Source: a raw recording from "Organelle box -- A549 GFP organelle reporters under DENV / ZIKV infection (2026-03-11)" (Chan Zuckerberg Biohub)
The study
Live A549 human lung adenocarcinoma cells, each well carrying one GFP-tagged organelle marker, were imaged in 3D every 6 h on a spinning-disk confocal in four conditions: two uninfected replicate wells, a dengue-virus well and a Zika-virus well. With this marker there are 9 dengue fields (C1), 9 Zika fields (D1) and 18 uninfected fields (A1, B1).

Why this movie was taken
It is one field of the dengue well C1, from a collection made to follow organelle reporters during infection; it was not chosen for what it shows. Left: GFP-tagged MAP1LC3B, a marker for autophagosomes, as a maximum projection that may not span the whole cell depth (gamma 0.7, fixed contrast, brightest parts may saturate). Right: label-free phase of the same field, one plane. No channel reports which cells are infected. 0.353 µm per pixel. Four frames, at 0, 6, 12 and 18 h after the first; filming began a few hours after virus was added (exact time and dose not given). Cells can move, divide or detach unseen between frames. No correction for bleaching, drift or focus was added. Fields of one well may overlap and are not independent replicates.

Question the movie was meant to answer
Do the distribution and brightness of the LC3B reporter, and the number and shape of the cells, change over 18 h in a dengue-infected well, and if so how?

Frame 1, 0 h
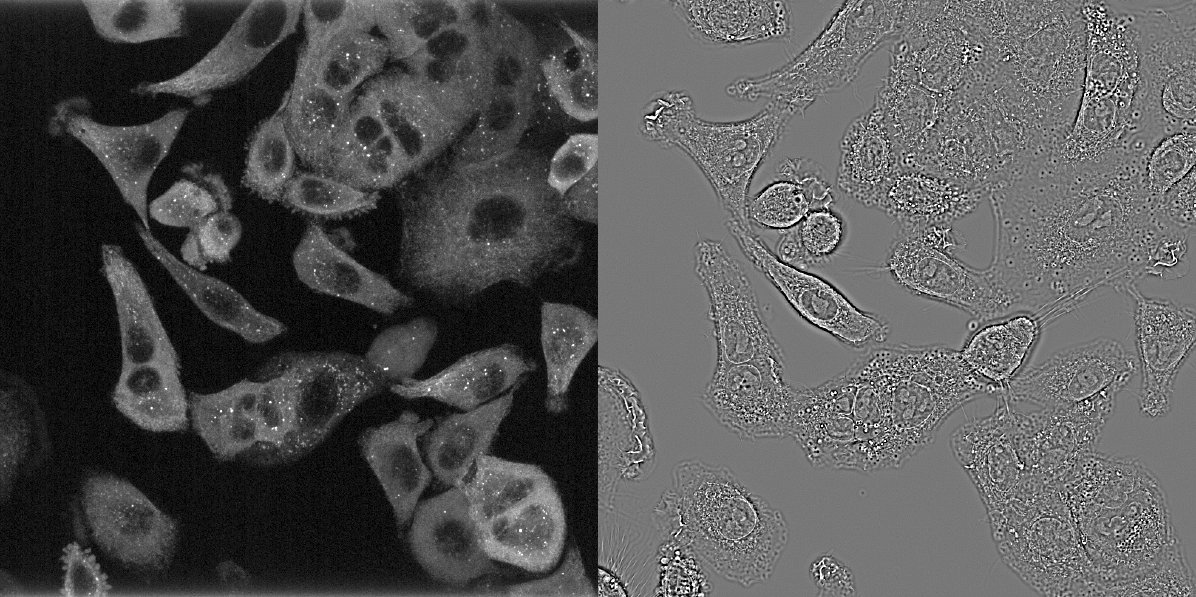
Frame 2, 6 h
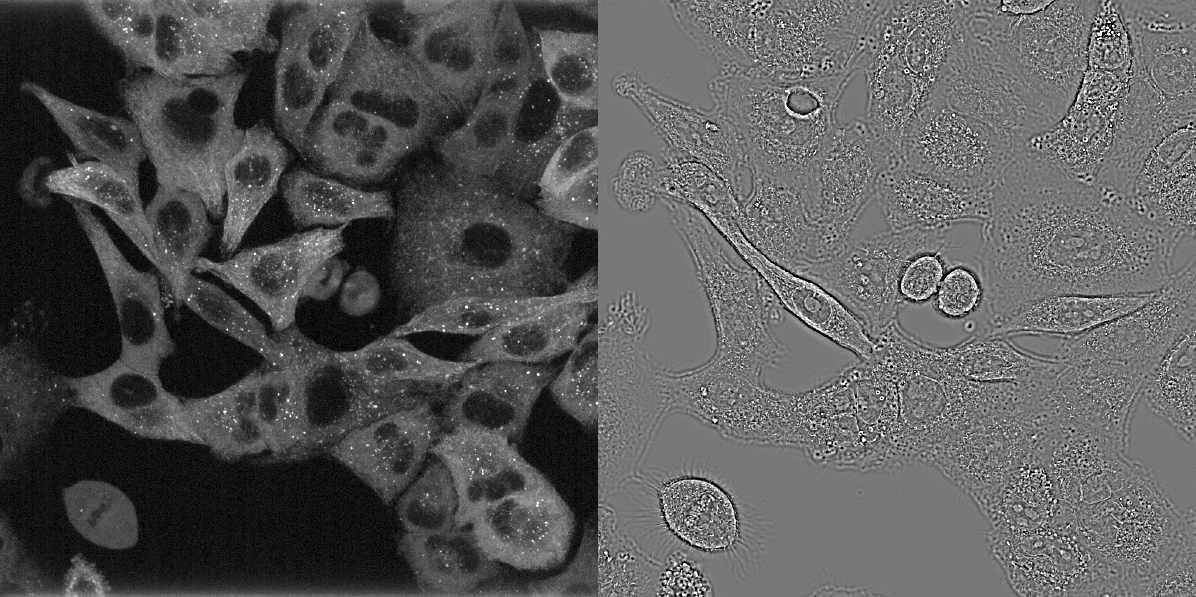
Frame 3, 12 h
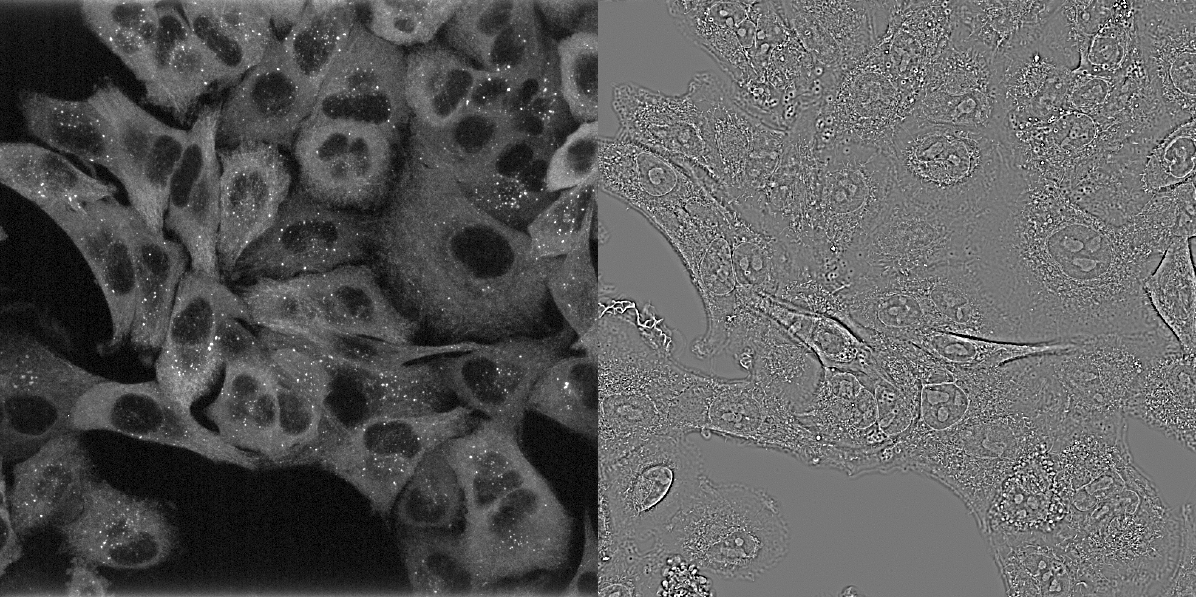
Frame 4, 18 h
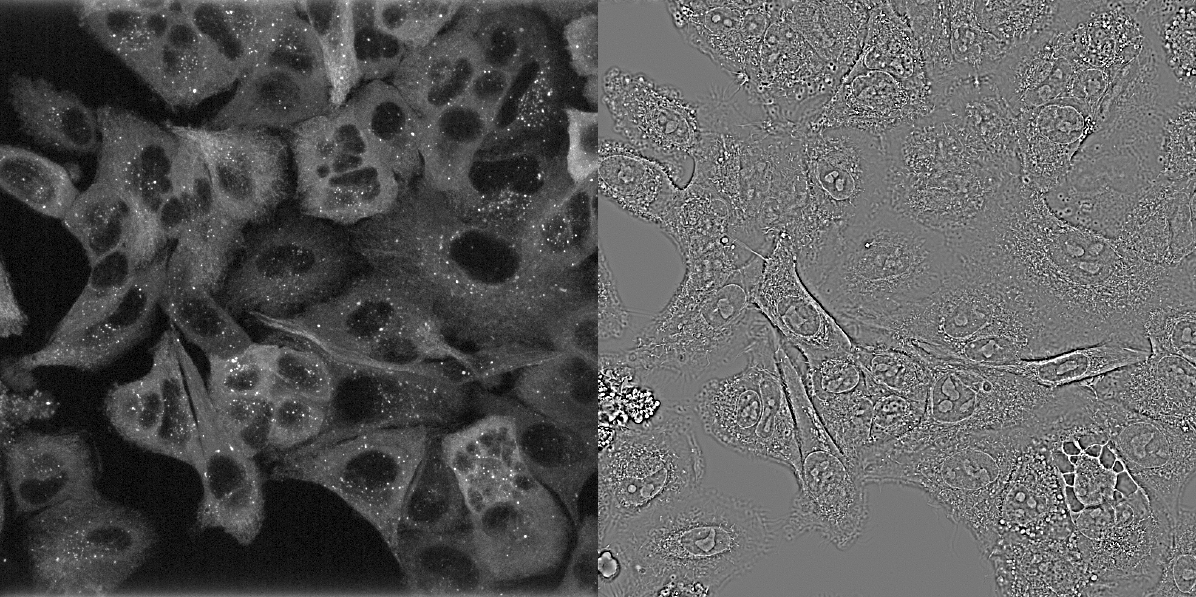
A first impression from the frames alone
One end of a cell fills with packed, angular, LC3B-excluding vacuoles within 6 h, beside a neighbour already granular at 12 h. Seen: at 18 h a group of sharply bordered, polygonal compartments excludes the reporter and surrounds a granular, puncta-bearing centre. The cytoplasm between them is brighter than the rest of the cell. None are visible at 12 h, but phase already shows a densely granular, refractile area next to this site at 6 and 12 h. Inference: adjacent swelling vacuoles would flatten against each other, giving the angular outlines. Candidates are ER- or endolysosome-derived vacuolation (paraptosis-like), swelling of macropinosomes, or breakdown of an overlying or engulfed neighbour. The summary reports similar cells in another dengue field at 18 h and none in three uninfected fields, so a viral effect is plausible but unproven.

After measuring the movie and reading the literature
Angular compartments ring an infected-well cell's granular centre
Between 12 and 18 hours, one cell in a dengue-treated well gained a ring of about nine to ten angular, walled compartments around its granular centre; three roughly similar cells were seen in two of three other infected-well movies and none in two uninfected movies, too few to blame the virus.

The decisive tests cannot be run here: no z-stack, infection stain, ER, endosome or fluid label is available, and my automatic counts failed their positive control. What follows separates what is seen from what is inferred.

Seen: in one cell, or cell pair, of the main movie, a ring of about nine to ten polygonal, thin-walled compartments surrounds a granular, LC3B-puncta-bearing centre at 18 h. At 12 h the same place was an ordinary granular zone. Phase and GFP agree in position by eye.

The first description needs four limits. The reporter is reduced, not absent: nine points average 155, against 278-312 in the rim and 52-61 in nuclei; one of nine exceeds the lower cytoplasm. Only five of nine are clearly darker in phase than empty ground, so a watery interior is not shown. A line between the nuclei up to 12 h suggests that the 'end' may be a whole cell. The granular neighbour keeps its droplets without vacuolating and resembles a cell in an uninfected field.

Elsewhere, by unblinded eye, two cells in DENV_8 and one in ZIKV_0 look similar at 18 h: two of three other infected movies. DENV_4 has no clear case. Neither of two uninfected movies has one. Four cells, one well per virus and two control fields cannot establish a viral cause.

I favour vacuoles inside one cell, because the rim and the island have equal GFP and the walls are complete. The main rival is fluid between overlapping or retracting cells. A maximum projection could make a covered gap look like a half-bright vacuole: a gap beside the main cell reads 73, near the dimmest compartment at 94. Phase is a single plane and high-pass in appearance, so dark borders may be halos of bright walls. Projection could not create the walls seen in phase, but it can mislead about whether the spaces lie inside the cell. The six-hour spacing hides how they formed. An engulfed cell is less likely.

The record reports nothing on this and has no paper. The nearest results that I opened are vacuolisation of Zika-infected human myoblasts (PMC7508361) and a review of ER-derived vacuoles and paraptosis-like death in Zika infection (PMC6971992). The primary report was inaccessible. What may be new is only the ring-like form in a dengue-exposed A549 cell; ten searches of an open collection do not establish absence. I score it as a probable new case of a known kind, with cause, origin and even position inside the cell untested.

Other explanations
1. Extracellular pockets between overlapping or retracting cells (about 30%). FOR: a projection turns a covered gap into intermediate GFP, and a gap beside the cell reads 73; DENV_8 cells are retracted against neighbours; an uninfected field has fibre-bridged gaps beside a mitotic cell. AGAINST: bright rim outside the ring; complete walls round a granular centre; the uninfected gaps do not form such a ring. Not excluded.
2. Cell-in-cell or an engulfed, dying neighbour (about 10%). FOR: an island inside a ring, with no clear GFP-dark nucleus. AGAINST: at 6-12 h the site is the cell's own granular zone; no entering cell seen at 6 h spacing; one DENV_8 central body holds a normal-looking nucleus.
3. Macropinosome or endolysosome swelling instead of ER: inside the 55%, not separable.
4. Non-viral cause (light, crowding, reporter load, chance): at least as likely as the virus on four cells and two control fields. The two uninfected fields show none, but similar cells could be missed at low frequency.
5. Imaging artefact (under 5% for the structure as a whole): two channels agree in place and the surrounding region is sharp. The apparent dark interiors could still be partly phase halos.

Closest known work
Nearest opened: PMC7508361 (passages), Zika in human myoblasts: caspase-independent cytopathic effect with strong vacuolisation by EM at 48 h. Same: flavivirus and cytoplasmic vacuoles. Differs: virus, cell type, method, and infection was established. It says it is unclear whether paraptosis is general to Zika infection.
PMC6971992 (opened, passages), review: extensive ER-derived vacuoles and paraptosis-like death in Zika-infected cells by time-lapse and EM, citing Monel et al. 2017. Differs: Zika, with ER origin reported and death seen.
PMC5470047 (Monel et al. 2017; not in the open collection): known only through those two papers; dengue or A549 content not checked.
PMC8121593 (abstract opening only): dengue exposure vacuolates monocytic phagocytes. Differs in cell type.
PMC9640912 (term search without match; abstract opening only): live ER imaging in dengue infection; content on vacuoles not established.
PMC9267113 (abstract opening only): drug-induced methuosis in A549, a non-viral route to fluid-filled vacuoles in this cell line.
Left as possibly new: only the ring-like polygonal form in a dengue-exposed A549 cell, in label-free phase with LC3B.

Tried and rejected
Two compartment detectors, neither usable. The first fired on debris, edges and granules in all conditions: largest cluster 5 in main frame 4, tied with debris, and 4 in both DENV_4 and uninfected un2_6. The stricter one gave 0 hits in the 8 uninfected frames and 2, 2, 1 at 18 h in DENV_6, DENV_4, DENV_8, but recovered 2 of about 9-10 visible compartments, missed the ZIKV_0 cell and caught small round bodies in DENV_4. Its zeros are not evidence of absence. The un2_6 clusters were granules and a rounded cell. The granular neighbour as a precursor was rejected. A sixth movie was refused; two folders seen in a listing were not opened.

